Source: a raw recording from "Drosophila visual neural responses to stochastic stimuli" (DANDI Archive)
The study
The authors altered ion channel expression in single cell types of the fly's motion-detection circuit, to ask how the timing of inputs relates to the speed tuning of the direction-selective T4 (light-edge) and T5 (dark-edge) cells. T4 receives excitation from Mi1 and Tm3 and inhibition from Mi4 and the amacrine cell CT1.

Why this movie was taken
It is one of many recordings made to compare manipulated and control flies. By its label, this female is a genetic control: CT1 driver, no manipulation. T4 and T5 in the optic lobe of the living fly express GCaMP6f (brighter when calcium rises), imaged by two-photon at 930 nm. Left: fluorescence. Right: dF/F against each pixel's 25th percentile in the clip, black -34.3% to white +438.5%. The clip covers 0-59.69 s (195 frames, each averaging 4 raw frames, about 0.31 s apart), the first 780 of 12762 raw frames; times assume 13 Hz (a series header says 3 Hz, taken as an error). Averaging hides faster changes. The session included sine-wave gratings, but stimulus times are not stored. Horizontal stripes or uniform flicker are probably stray stimulus light; black margins and jumps can come from motion correction. Scale and orientation unknown.

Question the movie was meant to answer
Where and when, if at all, does T4 and T5 calcium change in a control fly during a visual stimulus session?

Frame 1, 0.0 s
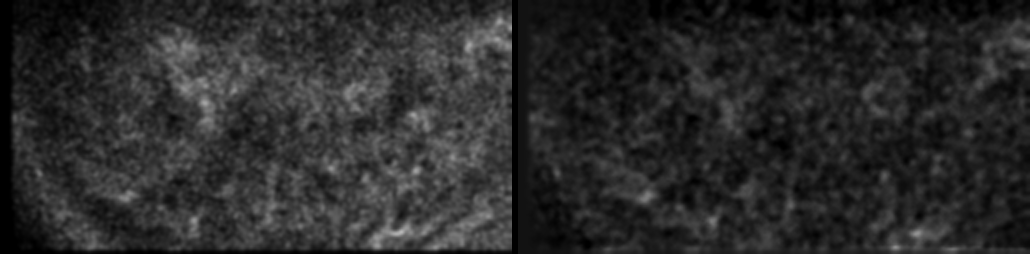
T4 and T5 are the fly's first strongly direction-selective neurons for light and dark edges. In the known anatomy, T4 dendrites lie in medulla layer 10 and T5 dendrites in one layer of the lobula. Both send axons to the lobula plate, where four layers each collect one of the four cardinal directions of motion (PMC7069908). Each T4 cell compares neighbouring points in visual space: fast excitation from Mi1 and Tm3 is combined with offset inhibition from Mi4 and CT1, so its membrane depolarizes most when a pattern moves in the preferred direction. Calcium then enters and GCaMP6f brightens. In this control CT1 should work normally, so the responses give the reference against which altered input timing can be judged.

At the start the population is probably not fully at rest. GCaMP6f looks weak and grainy, but dF/F already averages about 24% above each pixel's baseline, and it is higher along a branching band and in streaks at the margins, probably neurite bundles or terminals with some extra calcium. A faint ring in the close-up could be a cell body with a sensor-poor nucleus or a loop of neurites. One frame cannot separate weak activity from an effect of scan onset, or T4 from T5.

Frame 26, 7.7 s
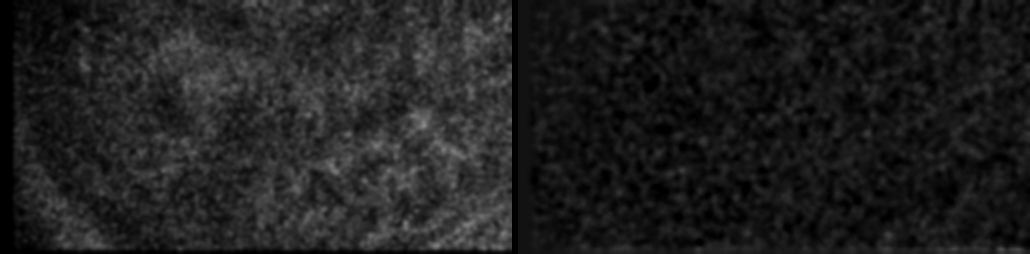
T4 and T5 give a brief, widespread calcium response and then settle into rest. At 0.3 s GCaMP6f jumps across the neuropil, with mean dF/F near 48%, strongest in the branching band, a cluster at the far edge and the marginal streaks. The rise scales with how brightly each place is labelled, so it comes from the sensor in the neurons and is not just screen light added evenly to the image. Most of it is gone by 1.5 s. One small, forked structure near a tissue margin outlasts the rest, peaking near 120% at 0.9-1.2 s and fading to baseline by about 2.5 s, as if calcium stays longer in a few neurites there. From 2.5 to 7.7 s, dF/F is only grain while dim basal fluorescence still outlines the neuropil, so the sensor is present but calcium is low.

The sudden onset and smooth decay would fit a response to the screen or the laser switching on, with calcium then pumped out and buffered. The tissue outline does not shift, so a focus change is not needed. The later quiet fits the absence of an effective motion stimulus.

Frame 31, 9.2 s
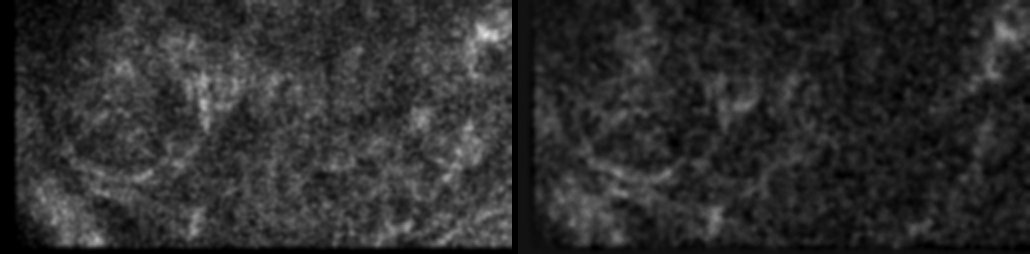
T4 and T5 leave rest and enter a patterned calcium rise at several sites within about a second. GCaMP6f is still near baseline at 8.3 s. By 8.6 s dF/F rises along part of the field's edge. By 8.9 s a thin curved band and small spots brighten, and by 9.2 s the signal reaches a forked structure farther in and the far end of a second band, whose first-active patch is already fading. That second band is therefore lit from one end to the other, while the curved band holds its place and keeps brightening.

The general background also starts to climb, which suggests that stray light from a brightening screen arrives with the response, so light-edge T4 cells are the likelier source. Neighbouring T4/T5 columns view neighbouring points in space, so the ordered spread along one band would fit an edge crossing the retinotopic map. The narrow bands could be direction-tuned layers or dendritic sheets. Inactive tissue keeps its place, so movement is an unlikely cause.

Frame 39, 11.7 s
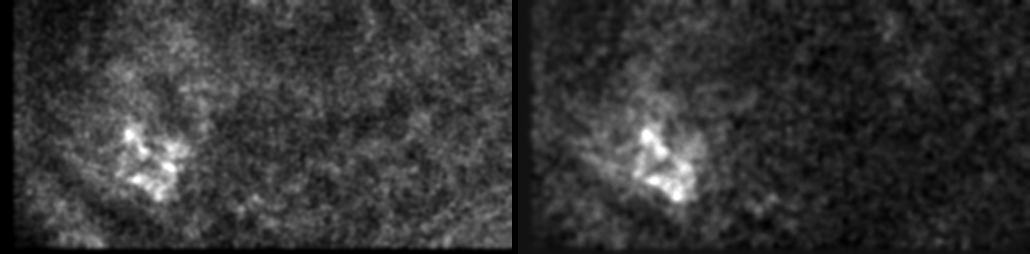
T4 and T5 calcium eases after the first activity, then surges in one compact group of neurites. GCaMP6f in the curved band and forked structure peaks at 9.5-9.8 s and falls by roughly 40-50% by 10.8 s, without reaching baseline, while the cluster at the far edge fades almost completely. A broad patch at the opposite margin goes the other way, climbing to nearly 100% dF/F by 11.1 s. By 11.4 s a thin, straight process and a beaded row of varicosities brighten beside the curved band. At 11.7 s a tangle of swellings there reaches near the top of the dF/F range, a several-fold rise, while most of the neuropil stays far lower.

This confinement suggests strong drive to a few neighbouring columns, with calcium entering at terminals or dendrites as motion crosses their receptive fields. Inactive tissue stays within about one pixel of its usual place, so the change of outline reflects newly active neurites rather than tissue sliding through the plane. Other flies of the dataset also show a surge near this time, which points to a shared visual stimulus.

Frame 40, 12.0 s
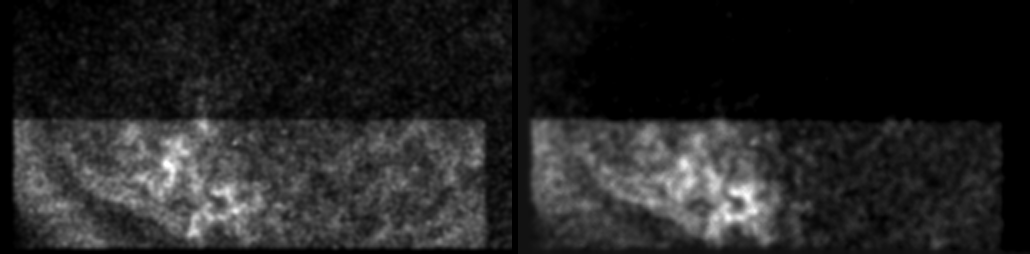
T4 and T5 activity moves from the first tangle into the processes next to it. The tangle starts to dim (about 255% to 180% dF/F) while a ring-like cluster beside it, only modestly raised 0.3 s ago, becomes as bright as the tangle was. Moderately raised GCaMP6f fills a broad area around them, crossed by a dark curved gap, probably a layer boundary or sensor-poor tissue, and the thin process near the margin is now strongly active. The opposite side of the neuropil stays much nearer baseline. One group rising as its neighbour falls is what motion crossing adjacent retinotopic columns would produce.

The blank strip, with its straight edge, is missing tissue from displaced frames, not inhibited cells, so nothing can be said about calcium there. The visible part, however, still matches the usual anatomy to within about a pixel, so the cluster is a new active site rather than the old tangle displaced. The displacement may be a brief movement of the fly, or the alignment may have been misled by the bright activity.

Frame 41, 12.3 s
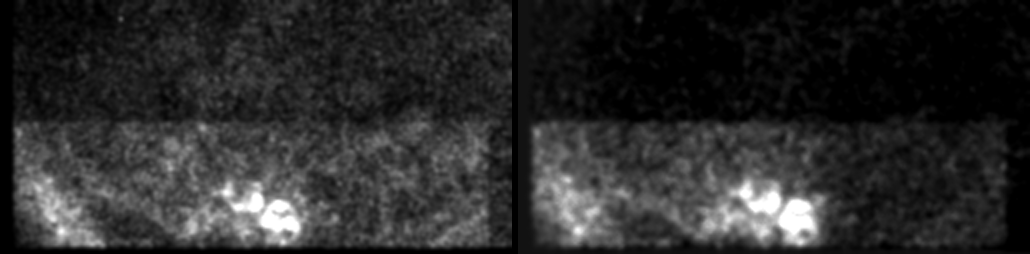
T4/T5 calcium advances another step along the row of processes. The ring-like cluster stays bright and, just beyond it, compact, rounded swellings rise from near 50% to over 200% dF/F, the largest a closely apposed pair split by a thin, dimmer seam. They are very bright in raw GCaMP6f fluorescence as well, so a low baseline alone does not create them. The tangle that started the sequence has fallen to about a third of its peak. A broad patch at the margin reaches its own maximum, about 200%, perhaps a separate layer such as a dendritic one.

The collapse behind the front is not too quick for the sensor: these sites lose half their signal in about 0.3-0.4 s, close to the 0.43 s half-decay of GCaMP6f in fly larval motor boutons (PMC4846379). The visible tissue keeps its usual outline, apart from the blank strip left by displaced frames. Strong calcium entry into successive groups of varicosities therefore explains the changing shapes better than movement through the plane.

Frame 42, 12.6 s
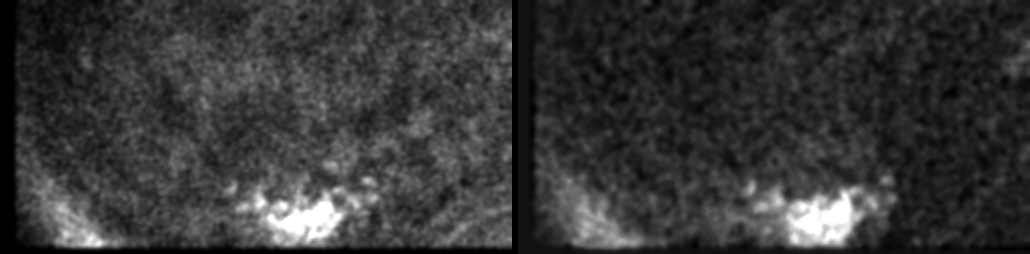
T4/T5 activity reaches a wider, lobed group of processes and leaves the ones behind it. The mass peaks near 300% dF/F and is flanked by small beads that resemble varicosities on fine neurites, while the ring-like cluster has dropped to less than half its earlier signal and the first tangle is nearly quiet. The next site along the row is just beginning to rise. The patch near the margin is still raised but past its peak. Most of the neuropil lies near baseline, so the response remains confined to a narrow strip.

The blank strip is gone, and inactive tissue is aligned with its resting appearance to within two pixels. The lobed mass is therefore a different set of active terminals or dendrites, not the same bright object changing shape as the brain moves. A front about one group wide, advancing every 0.3 s, fits an edge sweeping across neighbouring columns.

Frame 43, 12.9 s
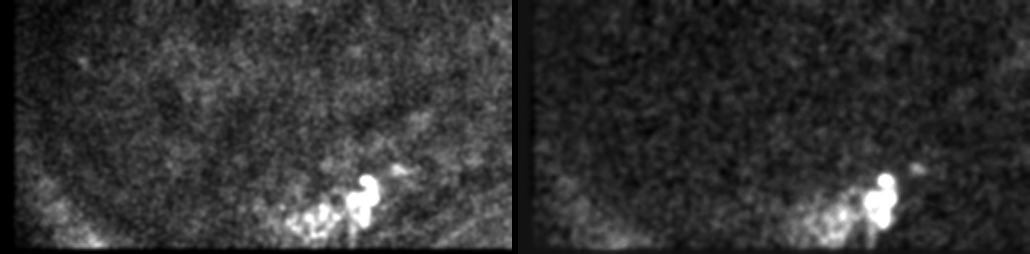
T4/T5 activity passes from one group of processes to its neighbours. The lobed mass falls to about half its peak as a grainy patch, while a stack of rounded swellings just beside it rises to the top of the dF/F range and a small separate spot lights up beyond. The patch near the margin fades in the same 0.3 s.

The surrounding anatomy holds still. A faint bead and a small dark gap seen at 12.6 s keep their places, and the bead's position becomes the uppermost swelling, while the dim basal neuropil pattern persists. That favours calcium entering these varicosities in place. The dimming of the mass is about what GCaMP6f allows once drive ends.

Neighbouring columns lighting in sequence fits motion crossing the retinotopic map. A front moving the same way appears within about a second of this in other flies of the dataset, as a shared stimulus would produce.

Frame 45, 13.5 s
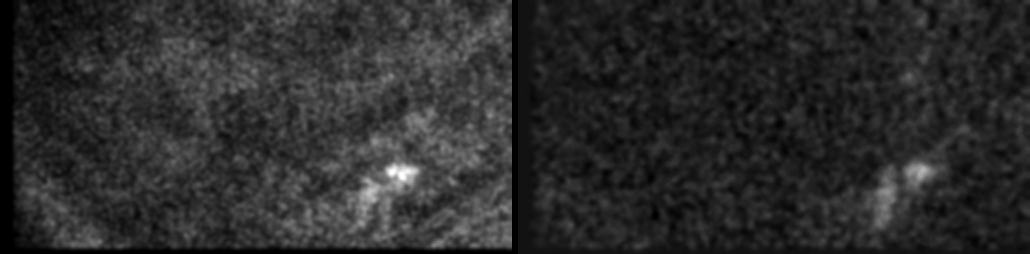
T4/T5 activity moves one more step along the same row of processes and then subsides. The stack of swellings starts to dim by 13.2 s, while the small spot beyond it grows into a bright, compact patch near 300% dF/F. By 13.5 s the stack has fallen to about a third of its peak and the patch to about 60%, and the lobed mass that led the sequence has returned almost to baseline.

Each group fades where it stood, with inactive tissue unmoved, so calcium is being cleared from the neurites as drive passes on. Fine swellings blur together as they dim, which is expected when signal sinks toward noise.

From 11.4 to 13.5 s the active front has crossed more than half the imaged field in about 2 s, with five neighbouring groups peaking in turn. Motion sweeping the retinotopic map explains this well. The background light rose during the same episode, so a moving light edge exciting T4 is the likely cause.

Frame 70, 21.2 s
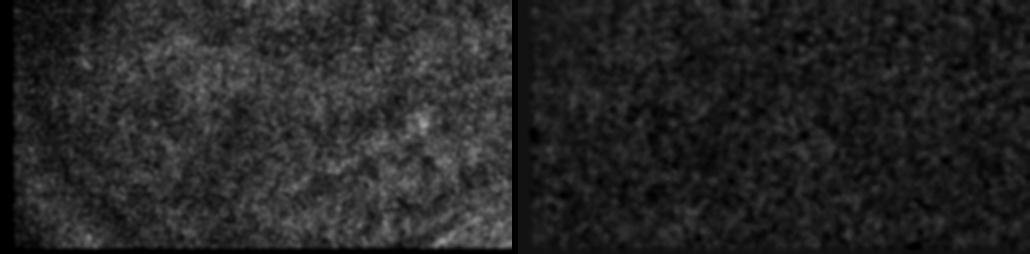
T4 and T5 return to rest and stay there for several seconds. By 14.2 s the last two active groups have lost their extra GCaMP6f signal, and through 21.2 s no patch rises and persists. The sensor is still present: dim neuropil, the streaks near the margin and a small basal spot just beyond the formerly active patch keep their places. Calcium has probably been extruded and buffered.

The whole field is nevertheless brighter than it was at 3-7 s, lifting dF/F by about 16% everywhere. The added light is the same in dark and bright tissue, so it is stray light from a brighter screen and not a tonic calcium rise.

This suggests that the screen was dark before the first episode and light after it. A light edge sweeping across would make that change and would excite T4 column by column. Bright but static light then drives no lasting response, as expected of cells that report moving contrast. Fly movement alone would not leave the background raised.

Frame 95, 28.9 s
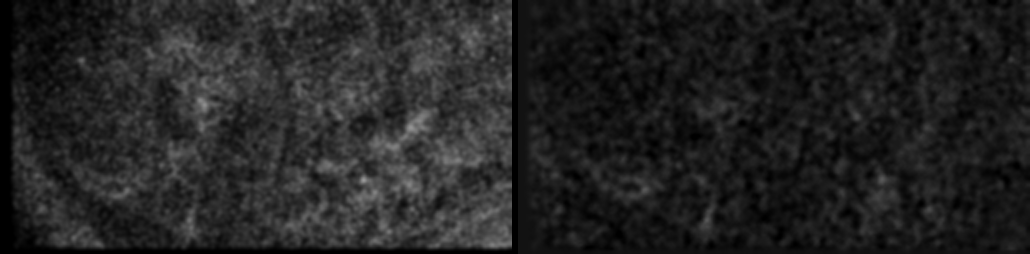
T4 and T5 leave rest for a second activity episode, a wave that crosses the neuropil in the same direction as the first. GCaMP6f is at baseline until 23.1 s. At 23.4-23.7 s two thin segments on the starting side become strongly bright, edging a moderately raised area. By 24.3-24.6 s activity is in swellings midway across, near 250% dF/F at their brightest, and by 25.2-25.5 s in a compact spot on the far side. All are quiet by 26.2 s. In its second half the wave follows the strip used at 12-13.5 s.

Background light falls from about 21.5 s to 26.5 s, so this wave accompanies a darkening screen. A dark edge moving in the same direction would do this, and T5 would then be the main responder. T4 and T5 subtypes sharing a preferred direction end in the same lobula plate layer (PMC5582866), which would explain the shared strip. The first two segments barely responded during the earlier wave's visible frames and may be T5 compartments.

At 28.9 s a forked process, a curved band and a few patches rise weakly.

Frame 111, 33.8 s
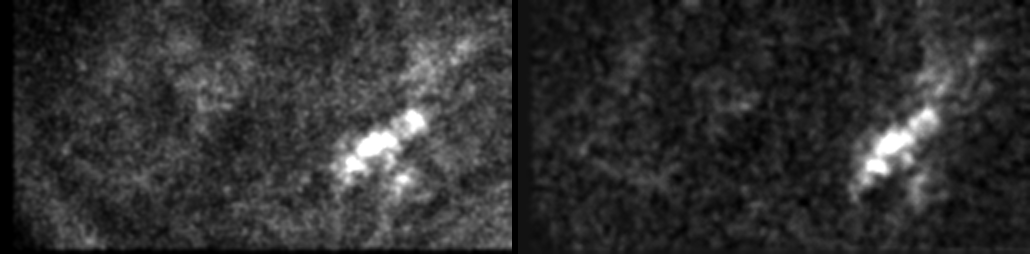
T4 and T5 mount a long local response, and then a new wave enters from the opposite side. A bead above a lobed cluster, at about the site of the stack that peaked at 12.9 s, rises from 28.9 s, stays above 90% dF/F from 29.8 to 32.3 s and is gone by 33.2 s. A swelling on a thin process near the margin peaks at 30.5 s and fades sooner. The stable outline favours sustained or repeated calcium entry, but it matches no large change in background light and most other flies show nothing similar, so it may not be driven by the main stimulus.

From 32.9 to 33.5 s the curved band and forked structure return to nearly 100%, as they did at 9-10 s, while the background brightens again. Swellings near the far margin peak at 33.5 s, and by 33.8 s a chain farther in nears the top of the range over an already labelled streak as those at the margin dim. This looks like a front starting inward, probably T4 responding to a light edge from the other side.

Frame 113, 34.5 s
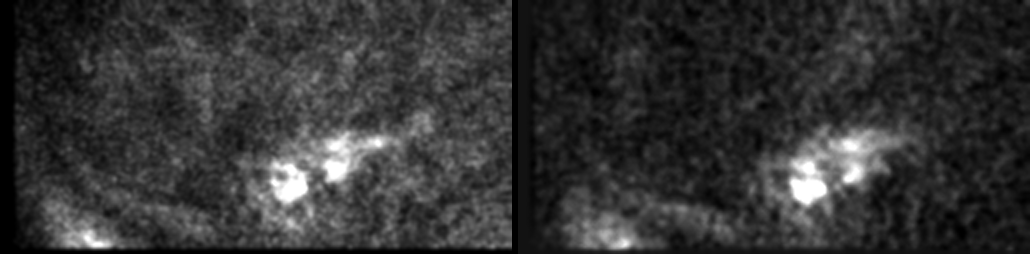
T4 and T5 calcium travels along a row of neighbouring processes, with each group peaking as the one before it declines. The tail toward the margin is gone by 34.2 s and the bead at that end dims, while GCaMP6f in the middle of the chain broadens into a bright, lobed mass above 300% dF/F. A weaker spot beyond it then becomes the brightest swelling at 34.5 s, near 335%, as the mass breaks into fading remnants. On the opposite side, a patch near the margin brightens with a faint band.

The wave runs opposite to the two earlier ones, and its path is offset from theirs by a few hundredths to a tenth of the field width. Lobula plate layers 1 and 2 lie side by side and prefer opposite horizontal directions (PMC5582866), so two such layers answering in turn would give this pattern. The fading bead and several swellings keep their places, and inactive tissue shifts by at most three pixels, far less than the wave travels, so sequential calcium entry explains it best.

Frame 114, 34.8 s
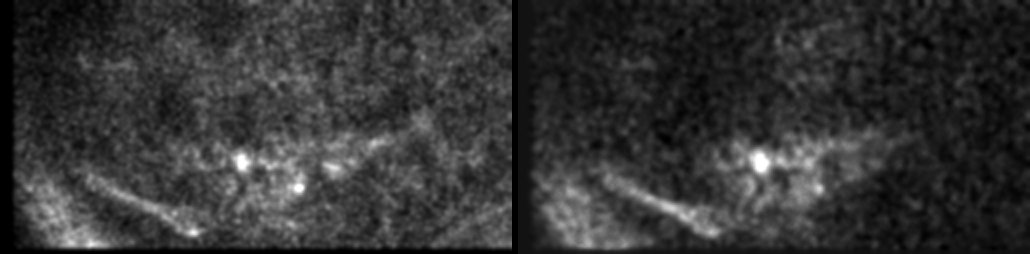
T4 and T5 activity reaches the next group of processes in the row while the earlier ones fall quiet. The swelling that led at 34.5 s drops to about half and shrinks to a small bead, and a compact varicosity beyond it, only modestly raised 0.3 s ago, climbs above 300% dF/F. On the opposite side, the faint band becomes a sharp, thin process and the margin patch peaks near 150%.

The basal spot at the far end of the chain keeps its place, and the fading is no faster than GCaMP6f allows, so the wave gains one more step by calcium entry in place. Motion crossing neighbouring columns fits this.

The margin patch and thin process were also strongly active as the light wave passed at 12.0-12.3 s, but stayed near background in the darkening episode at 23-26 s, apart from a weak rise in the thin process. They could therefore be T4 compartments, perhaps dendrites in the medulla, responding to light edges moving either way.

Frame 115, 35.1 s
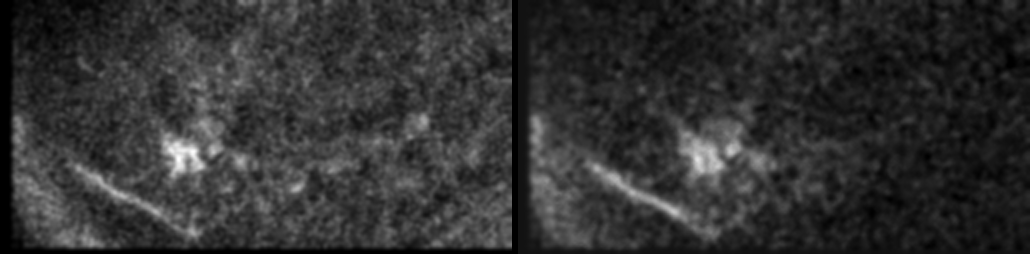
T4 and T5 activity takes another step along the row, into a lobed cluster of swellings and a bead beside it that were only slightly raised 0.3 s ago. The varicosity that peaked at 34.8 s has lost about half its signal. dF/F in the new cluster is lower, near 220%, and spread over several swellings, which could mean weaker calcium entry shared by more neurites. The processes farther behind are almost quiet, while the basal spot and the small bead keep their places.

Motion crossing neighbouring columns would produce this consistent order. The thin process near the margin now looks finer and extends farther, and the margin patch beside it changes outline as it fades. A drift of tilted neurites through focus could in principle look like this, but inactive tissue registers with its resting appearance without measurable shift in this frame, and fronts moving the same way cross other flies within about a second of this time. Both point to a visual response.

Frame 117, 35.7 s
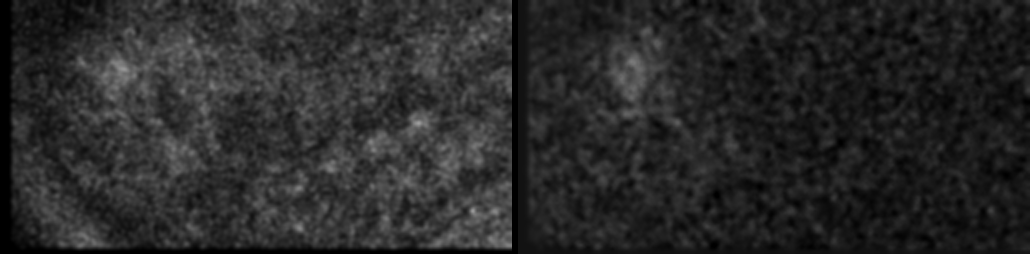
T4 and T5 calcium falls towards rest as the wave makes its last, weaker steps. By 35.4 s the lobed cluster and the thin process have lost about half of their extra GCaMP6f signal. A new patch rises beyond the cluster, joined to it by a few faint beads. It peaks at 35.7 s near 110% dF/F, softer in outline, while the cluster leaves a dim trace and the thin process is almost lost.

Cluster and process dim where they stood and the basal spot keeps its place. From 33.5 to 35.7 s the front has crossed more than half the field in about 2 s, close to the pace of the earlier waves but in the opposite direction. Motion leaving the imaged columns, followed by calcium extrusion and buffering, fits. The weak last step may mean weaker drive or fewer neurites in the plane. Two separate structures fading together need no focus change, since calcium clearance has the same time course in both.

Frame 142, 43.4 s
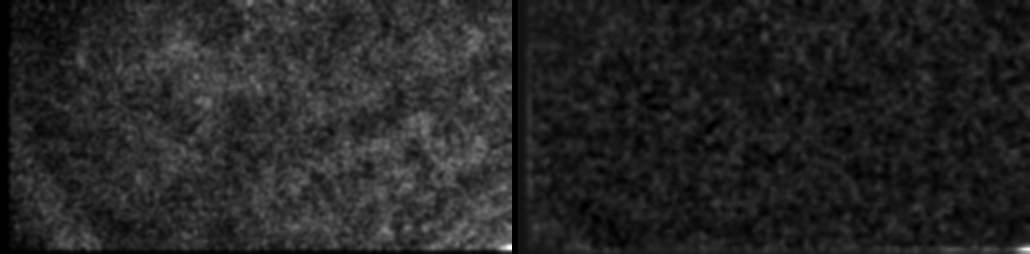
T4 and T5 return to rest and stay there for about 6.5 s. The last weak patch loses its extra GCaMP6f signal by 36.9 s, and after that no group of processes rises above the grain across the interior. Calcium has probably been extruded and buffered, with no effective drive arriving, although brief or weak responses could be missed. The basal spot and margin streaks stay in place while the active processes have vanished, which favours calcium clearance over a focus change.

As after the first wave, the whole field is brighter than before it, by about 13% in dF/F, and the extra light is nearly as strong in dark as in bright tissue. The screen is probably light and still again. A second light wave followed by quiet under steady brightness supports T4 answering moving edges rather than brightness itself.

A bright sliver growing in the extreme corner, up to about 42-43 s, in fluorescence as well as dF/F, is probably labelled tissue shifting into the field, where edge baselines are unreliable; local calcium entry cannot be excluded.

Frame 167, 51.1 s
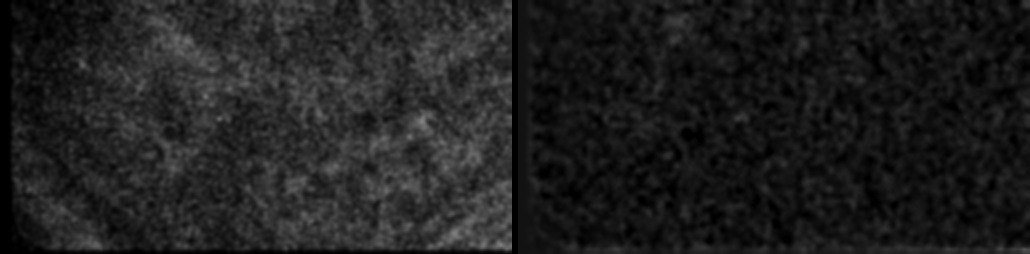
T4 and T5 leave rest for another activity episode, a continuous wave crossing the neuropil the same way as the one at 33.5-35.7 s. GCaMP6f stays at baseline through 45.2 s. At 45.8 s a few patches appear on the first side. By 46.5 s the front is a bright lobed group, the episode's peak, above 350% dF/F at its brightest. It passes along a beaded row at 46.8-47.1 s, reaches a cluster of swellings farther across by 47.4-47.7 s, and ends at 48.3-48.6 s in a thin process near the far margin. All is quiet by 49.2 s and stays so at 51.1 s.

The background dims from about 45 to 50 s, so a dark edge exciting T5 is the likely drive. The path resembles that of the 33.5 s wave, as if T4 and T5 with the same preferred direction shared a layer. The last thin process also lit up in the darkening episode at 23.4 s, although that wave ran the other way, so it could be a T5 compartment responding to dark edges in either direction. The corner sliver fades without spreading inward.

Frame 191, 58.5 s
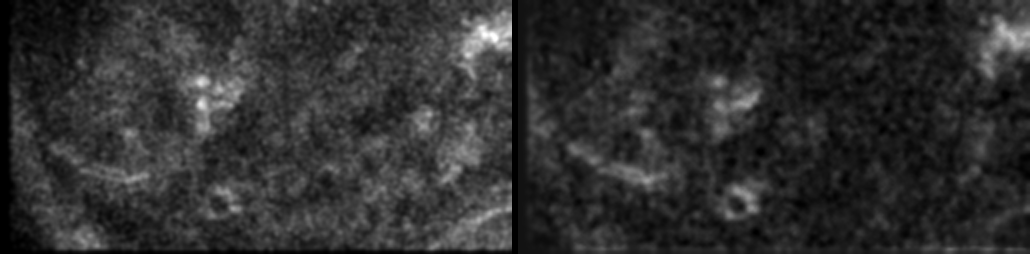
T4 and T5 stay at rest for several seconds, then enter a new activity episode that ends with several separate sites active at once. GCaMP6f is at baseline through 54.8 s. A small ring and marginal patches flicker weakly from about 55.7 to 57 s. From 57.2 to 58.2 s activity sweeps along a band near the far margin into a cluster at the edge, while the curved band and forked structure rise in place. By 58.5 s the forked cluster, the curved process, the ring and the far-edge cluster are all raised by more than 100% dF/F.

These are largely the structures active at 8.9-9.8 s and, in part, at 33 s, so the same compartments answer again. The background is climbing as it did then, and activity begins about now in several other flies, so a brightening screen probably triggers it through T4. The sites differ from those lit by the travelling waves and could be layers tuned to another direction. The basal spot keeps its place. The ring's dim centre could be a sensor-poor nucleus or a gap within a neurite loop.

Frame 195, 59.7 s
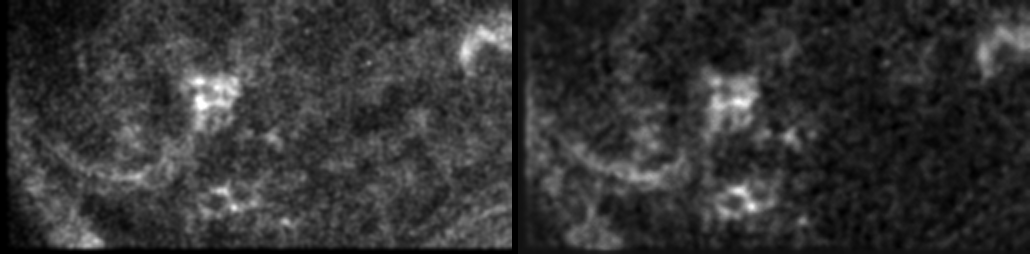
T4 and T5 calcium keeps building in place rather than passing along a row. GCaMP6f in the forked cluster climbs from about 125% to 227% dF/F over 1.2 s while its main swellings hold position, and a small bead beyond it, rising from 58.8 s, stays lit. The curved process remains active and its raised signal extends toward the cluster, while the far-edge group has passed its peak. A gradual rise at fixed sites fits sustained or repeated drive, with calcium entering faster than it is cleared. It could come from cells tuned to the current direction of motion, or from an edge moving slowly across their receptive fields. A shift of about two pixels by the last frame is too small to produce the climb.

The ring opens, looks like a branched process at 59.1 s, then becomes a brighter beaded loop, so neurites now seem likelier than a cell body.

The clip ends mid-response. This control shows calcium episodes separated by quiet, several of them waves that fall at similar times in other flies and with changes in background light, so most are probably visual responses.

